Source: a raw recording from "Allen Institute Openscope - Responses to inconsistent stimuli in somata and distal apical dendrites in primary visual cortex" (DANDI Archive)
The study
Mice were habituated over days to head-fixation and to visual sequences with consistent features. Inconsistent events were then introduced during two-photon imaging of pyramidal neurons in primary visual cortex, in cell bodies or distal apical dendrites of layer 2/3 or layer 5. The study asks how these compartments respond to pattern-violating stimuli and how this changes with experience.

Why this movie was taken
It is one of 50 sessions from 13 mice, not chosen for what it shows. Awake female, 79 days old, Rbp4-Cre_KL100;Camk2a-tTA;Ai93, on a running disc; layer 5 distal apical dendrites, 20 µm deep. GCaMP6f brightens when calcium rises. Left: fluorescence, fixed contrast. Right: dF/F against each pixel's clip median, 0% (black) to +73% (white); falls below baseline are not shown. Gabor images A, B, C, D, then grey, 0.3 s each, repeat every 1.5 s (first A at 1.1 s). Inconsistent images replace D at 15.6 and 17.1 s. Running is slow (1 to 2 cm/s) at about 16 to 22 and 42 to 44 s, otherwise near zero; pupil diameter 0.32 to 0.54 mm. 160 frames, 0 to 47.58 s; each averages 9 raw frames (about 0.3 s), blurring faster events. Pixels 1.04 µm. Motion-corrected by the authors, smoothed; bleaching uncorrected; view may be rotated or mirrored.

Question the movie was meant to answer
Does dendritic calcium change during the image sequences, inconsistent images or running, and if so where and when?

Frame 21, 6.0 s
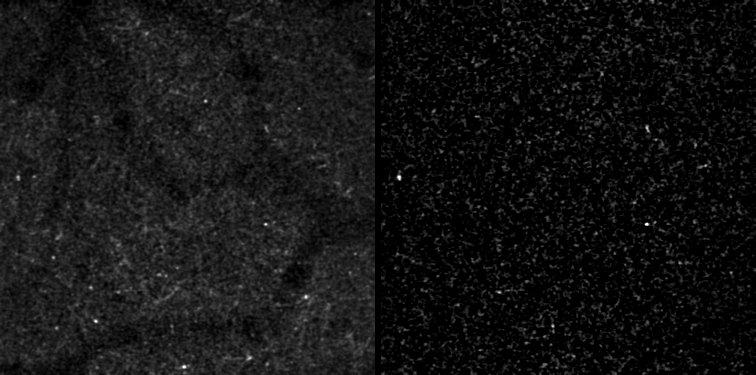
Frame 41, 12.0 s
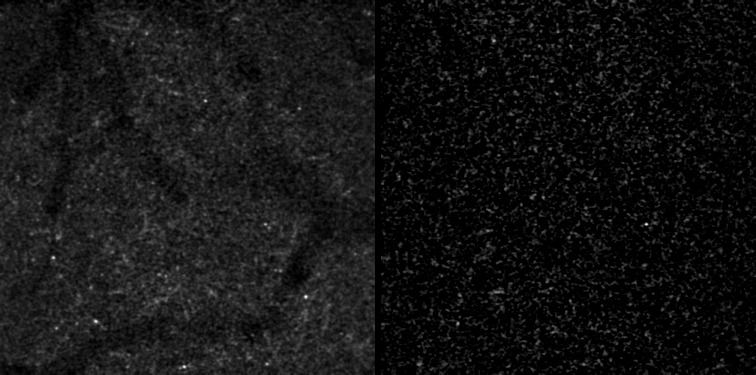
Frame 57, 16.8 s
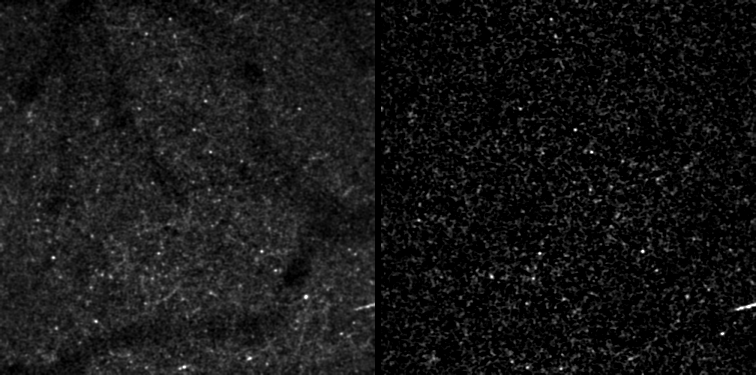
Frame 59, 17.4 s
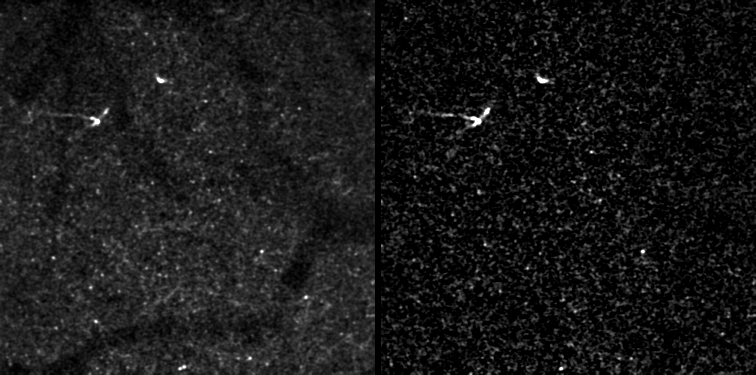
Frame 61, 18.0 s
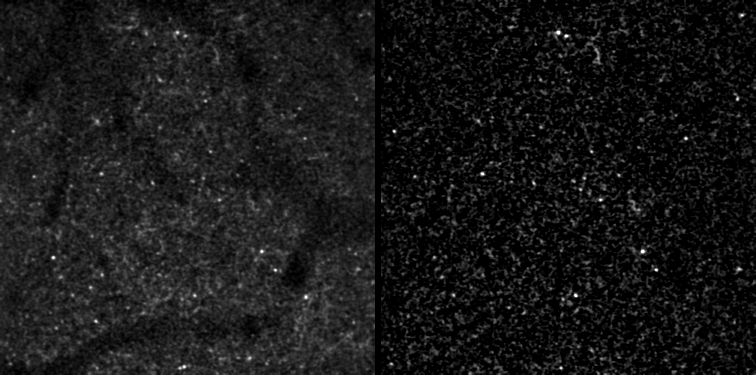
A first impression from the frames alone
The scattered set bursts in pairs that return about every 8.3 s, through stillness, running and arousal. The burst times in the notes (3.3, 6.0, 11.7, 13.8, 20.3, 22.1, 28.4, 29.3, 36.8, 39.8, 44.9, 47.3 s) group into six active windows of two bursts each. The windows start at 3.3, 11.7, 20.3, 28.4, 36.8 and 44.9 s, so successive starts are 8.4, 8.6, 8.1, 8.4 and 8.1 s apart, with several silent seconds between windows. The sampled frames agree: the spot above the gap is lit at 3.9, 6.0, 12.0, 20.3, 28.4, 29.6, 45.5, 46.1 and 47.6 s and dark at 8 to 11, 16 to 20, 24 to 27, 31 to 35 and 41 to 44.6 s. The notes call these bursts irregular because they tested only image locking. The period is about 5.5 image cycles, which would by itself make the bursts fall on different images. One neuron or coupled group with a slow pacemaker-like or network-driven rhythm near 0.12 Hz would be unexpected in awake cortex. This is inference: six windows is few, and the pairing was recognised after the fact. Vasomotion runs near 0.1 Hz and could move tissue, although the vessels hold their outlines and nothing dims during bursts.

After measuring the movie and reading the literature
One dendrite set bursts every eight seconds
In 1 clip of 6, about twenty small spots scattered across an awake mouse's visual cortex, probably branches of one deep-layer nerve cell, lit up together in six groups of bursts about 8.3 seconds apart, but six groups are too few to show a real clock and the rhythm was not seen again.

The test that would decide this, the full 70-minute recording, could not be run, and the replication I could try failed: the same sites in the mouse's two other sessions showed no rhythm (0 of 2), and nor did any of 22 tested sets in the five other movies. A rhythm at a tenth of the strength would have been detected there, if the same branches were in focus.

What is seen is nonetheless real. Layer 5 pyramidal neurons send a tuft of thin branches to the cortical surface, and a shallow imaging plane cuts it into scattered dots that flash together. Here 20 sites over about 300 by 350 µm share one time course; shifted traces recruit almost none. Other bright spots, image shifts and whole-field brightness do not follow it. One neuron's tuft is the natural inference from known tuft-wide events in mouse V1, but it is not proven: at least half of the sites pass threshold in only 7 of 13 bursts, pair correlation is 0.64, and a little structure remains beyond one source.

The timing is as the first reader described. Six windows start 7.8 to 9.0 s apart, whichever merging rule between 2 and 4 s is used, and dropping any one leaves the 8.3 s peak. The peak exceeds surrogates that shuffle bursts and silences (p=0.003). Rises have no fixed phase in the 1.5 s image cycle. Bursts are larger in the two windows near arousal, with the same spacing. One vessel of six first shared the period, but this weakened on re-measurement.

A clock is not shown. There are five intervals, noticed after the fact, and correction for about 32 tested sets raises p=0.003 to about 0.09. A model without a clock, in which bouts of bursts are separated by moderately regular silences, gives as strong a peak in 8 to 25% of runs; only very irregular silences are disfavoured. Permuting which silence follows which window gives p=0.05. Frame averaging and smoothing are unlikely to create the pattern, but a 48 s excerpt could.

I found no discussion of such a rhythm in the source passages read. The nearest opened result, PMC10781645, has visual-cortex cells with periodic activity near 0.011 Hz, ten times slower and perhaps due to running. What would be new is a period near 8 s in one layer 5 set. Bouts with recovery, regular by chance in a short window, remain my leading reading.

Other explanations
1. Motion or focus: rejected (<2%). Shifts SD 0.1 px, power 0.3-1.6 at 8.3 s against 25.7 for the set; 178 other bright spots correlate 0.12. Slow z movement was tested only through these spots.
2. Vasomotion: unlikely (3%). Against my reading: one of six vessels peaked at 8.3 s (power 8.4, r=-0.18). Re-measured at three thresholds it gave 2.4-4.1 at 8.3 s, r -0.05 to 0.20, no consistent lag. Vessel estimates are coarse; weak coherence is not excluded.
3. Arousal or running as timer: not supported. Field and pupil follow about 12.7 s, r with the set 0.11 and 0.30. Arousal may scale amplitude (2 larger windows of 6; not tested).
4. Image locking or orientation tuning: unlikely alone (5%). No preferred phase in 13 rises (R=0.23, p about 0.5); simulated tuning to one of four orientations, under one choice of response shape, gave 0 of 3000 (random) and 0 of 3000 (balanced). The true orientations were unavailable, so tuning itself is untested.
5. Epileptiform events: not supported. They are large and field-wide; here the field does not follow. PMC5604087: 0 of 11 in Rbp4;Camk2a;Ai93 with conditionality intact, 4 of 4 with germline recombination; this animal's recombination status is unknown.
6. Axon boutons: not excluded (about 15%).
7. Processing: averaging 9 frames (0.3 s) could merge fast bursts or alias a faster rhythm, but bursts last several frames, and aliasing of breathing or scanning should also appear in the 178 control spots, which peak at 12.5 s instead. Spatial smoothing cannot link sites hundreds of µm apart. The 48 s excerpt could itself produce the apparent regularity: this is the main remaining concern.

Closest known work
Nearest, opened: PMC10781645: a fraction of mouse visual-cortex cells had ultraslow periodic calcium activity (example peak 0.011 Hz). Same: slow periodicity of individual visual-cortex cells in awake mice. Differs: about ten times slower, viral GCaMP6m cells rather than layer 5 dendrites, wheel running; authors suggest running speed as the cause. Left as new, if real: a period near 8 s, in one set of layer 5 layer-1 processes, not following running.
PMC6974354 (opened): tuft-wide correlated transients (r=0.92) in V1 L5 neurons; explains the set, passages read do not mention periodicity.
PMC13733853 (opened): burst-quiescence in awake rabbit cortex under glutamate antagonist, about 0.4 Hz, population-wide; differs in cause, rate and extent.
PMC5604087 (opened): epileptiform events in GCaMP lines; differs in extent.
PMC6458908 (abstract only): infraslow spiking structure of individual prefrontal neurons. PMC7244196 (abstract only): infraslow rhythmic discharge of accessory olfactory bulb mitral cells.

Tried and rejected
Circular-shift null for membership; controls from 178 static spots, image shifts, whole field, pupil and six vessels; three-threshold re-measurement of the one suspicious vessel; several timing nulls, a tuning simulation and a clock-free bout model; leave-one-window-out; injection control in sessions 2 and 3; survey of co-active sets in six movies. In the survey this set was second largest of the main movie (12 sites, p=0.007). The largest (29 sites, 12.5 s, p=0.033, only 4 episodes) follows the arousal pattern and is not taken as a rhythm; two others in this movie came near 0.05. Not available: longer recording, true orientations, breathing, raw frame rate.

